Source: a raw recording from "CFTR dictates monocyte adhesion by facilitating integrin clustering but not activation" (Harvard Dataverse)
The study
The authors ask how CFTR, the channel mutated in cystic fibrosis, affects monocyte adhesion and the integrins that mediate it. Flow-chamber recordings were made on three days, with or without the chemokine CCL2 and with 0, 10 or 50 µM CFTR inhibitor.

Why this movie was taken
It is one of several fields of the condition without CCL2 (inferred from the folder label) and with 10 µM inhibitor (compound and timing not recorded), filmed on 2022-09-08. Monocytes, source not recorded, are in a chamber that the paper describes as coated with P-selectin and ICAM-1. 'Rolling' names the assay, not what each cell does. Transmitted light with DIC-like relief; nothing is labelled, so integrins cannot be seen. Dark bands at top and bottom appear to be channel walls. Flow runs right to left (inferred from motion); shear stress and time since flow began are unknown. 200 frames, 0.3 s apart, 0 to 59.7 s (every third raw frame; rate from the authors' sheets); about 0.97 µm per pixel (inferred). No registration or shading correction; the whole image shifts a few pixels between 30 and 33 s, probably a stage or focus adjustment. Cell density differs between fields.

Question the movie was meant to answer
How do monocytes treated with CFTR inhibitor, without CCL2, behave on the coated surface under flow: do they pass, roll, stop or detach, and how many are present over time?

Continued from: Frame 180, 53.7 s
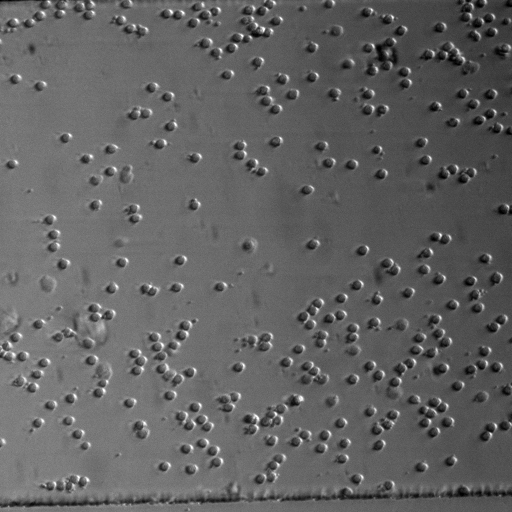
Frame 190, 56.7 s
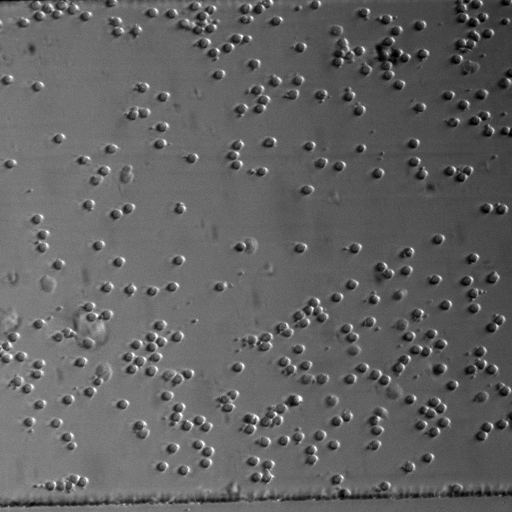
The monocytes still mostly roll, and brief docking on a slow cell can give way without dislodging it. Near mid-channel, the leader of an upstream pair lets go after 54.6 s and is probably the cell that appears, by 55.2 s, just downstream of a slow roller about 135 µm away. It drifts off by 55.8 s, blurs, and is sharp beside a pale body by 56.7 s, while the slow roller barely moves. Its contact was therefore weaker than the roller's own anchorage. That pale body is the held cell that began as oval: it is now broad and low in relief, yet still in place.

In the upper, upstream region, a group of about five cells bunches up and skips to a dark, fixed mass by about 55.8 s. By 56.7 s a similar group lies about 40 µm farther on, with cells also left at the mass, so only some were probably retained.

In the lower half, a pair skips to a slow foursome by 54.6 s, then slips on, still touching; a second pair joins the foursome by 56.7 s.

The other oval cell and a few dozen more have held for 56.7 s without spreading. The count is slightly above 300.

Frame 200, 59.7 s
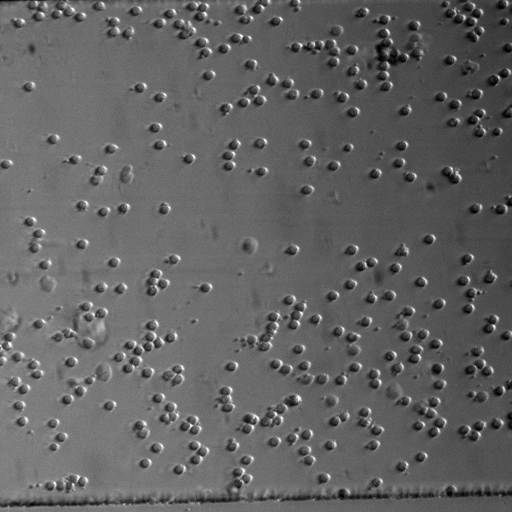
The monocytes still mostly roll as the movie ends. In the lower half, a newly arrived pair touches an isolated slow roller at 57.6 s and has moved on by 57.9 s, leaving that roller in slow motion. The pair meets a second slow cell, and by 59.7 s four cells cluster together, probably these three plus one that hardly moves. The anchored cell's own floor bonds probably decide whether a passing group stops.

In the upper, downstream region, a touching pair swings across the flow and has gone by 59.4 s, perhaps because turning changed the load on its tethers. Farther upstream, cells leaving a cluster after 58.8 s line up behind a slow cell, while blurred bodies arrive beyond the dark mass.

Between 25 and 30 cells, about one in nine of those present at 0.0 s, have held for the whole 59.7 s with little change of shape, including one oval cell; the other cell that began as oval is now a pale body roughly half again as wide. The count has risen by nearly 30%, from about 237 to 305, so arrivals exceeded losses. Most treated cells rolled with intermittent release and few stayed arrested. Any CFTR effect needs the uninhibited fields for comparison.

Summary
P-selectin on the floor tethers monocytes through short-lived bonds to PSGL-1, while ICAM-1 can hold them firmly once β2 integrins are activated. Neither can be seen here, so the bond types are inferred. From 0 to 59.7 s most treated cells rolled slowly: cells followed over 3 s moved at a median of about 1.3 µm/s, nine in ten below 4 µm/s, with no trend during the movie. Rolling was interrupted by sudden release and recapture: a pair skipped about 75 µm between 6.6 and 6.9 s, and one isolated cell re-tethered without neighbours after skips of about 35 µm at 22.2 s and 23.7 s. Slow cells collected rows and clusters; some soon broke up (16.8 to 18.9 s), others persisted for seconds (33.3 to 35.7 s). In any 3 s about a quarter of the cells did not measurably move, and a smaller minority held throughout. Of two oval held cells near mid-channel, one kept its shape; the other rounded up by about 28 s, gained a pale fringe from about 47 s and was a wider, low-relief body by the end.

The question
The movie answers this largely. Most inhibitor-treated monocytes roll, with repeated skips; some pass as blurred bodies. Between 25 and 30 cells, about one in nine of those present at the start, keep their positions for the whole minute, allowing for the image shift. Permanent detachment is hard to score, because a released cell is often recaptured or lost from view. The count rises by nearly 30%, from about 237 to 305 bodies (about ten of them pale), somewhat more in the upper half, so arrivals exceeded losses. The movie cannot show whether arrest uses integrins or whether CFTR inhibition changed anything. A second field of this condition (field 2) and an uninhibited field without CCL2 (field 2) behave alike, with about a quarter of cells still over 3 s; but another uninhibited field (field 5) is about 80% still, so two controls disagree. In one field with CCL2 and the same inhibitor about 85% are still, so the inhibitor at this dose does not abolish holding there. Matched replicates and known shear are needed.

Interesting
1. A held cell rounds up, then becomes a pale, broad body between about 47 and 59.7 s. It could have spread or lysed, and other pale bodies may share that origin. I am sure of the change, unsure of its cause. A viability dye and interference reflection imaging of the footprint would separate the two.

2. Some touching pairs skip and land together (6.9, 28.5, 45.3 s), while others part (43.8 s). Cell-to-cell adhesion may outlast floor tethers, perhaps through L-selectin and PSGL-1 (a bond known between other leukocytes, PMC5437312) or attached platelets. I am confident of the joint movement, not the molecules. Blocking antibodies and platelet (CD41) staining would test this.

3. Cells lodge against anchored neighbours, and sometimes contact is followed by release (30.6 to 31.2, 52.2 to 53.1 s). Stopping may thus reflect shielding or blocking rather than integrin activation, biasing arrest counts in crowded fields. I am moderately sure. Tracking cells at several densities, with beads mapping local flow and β2-integrin blockade, would test it.

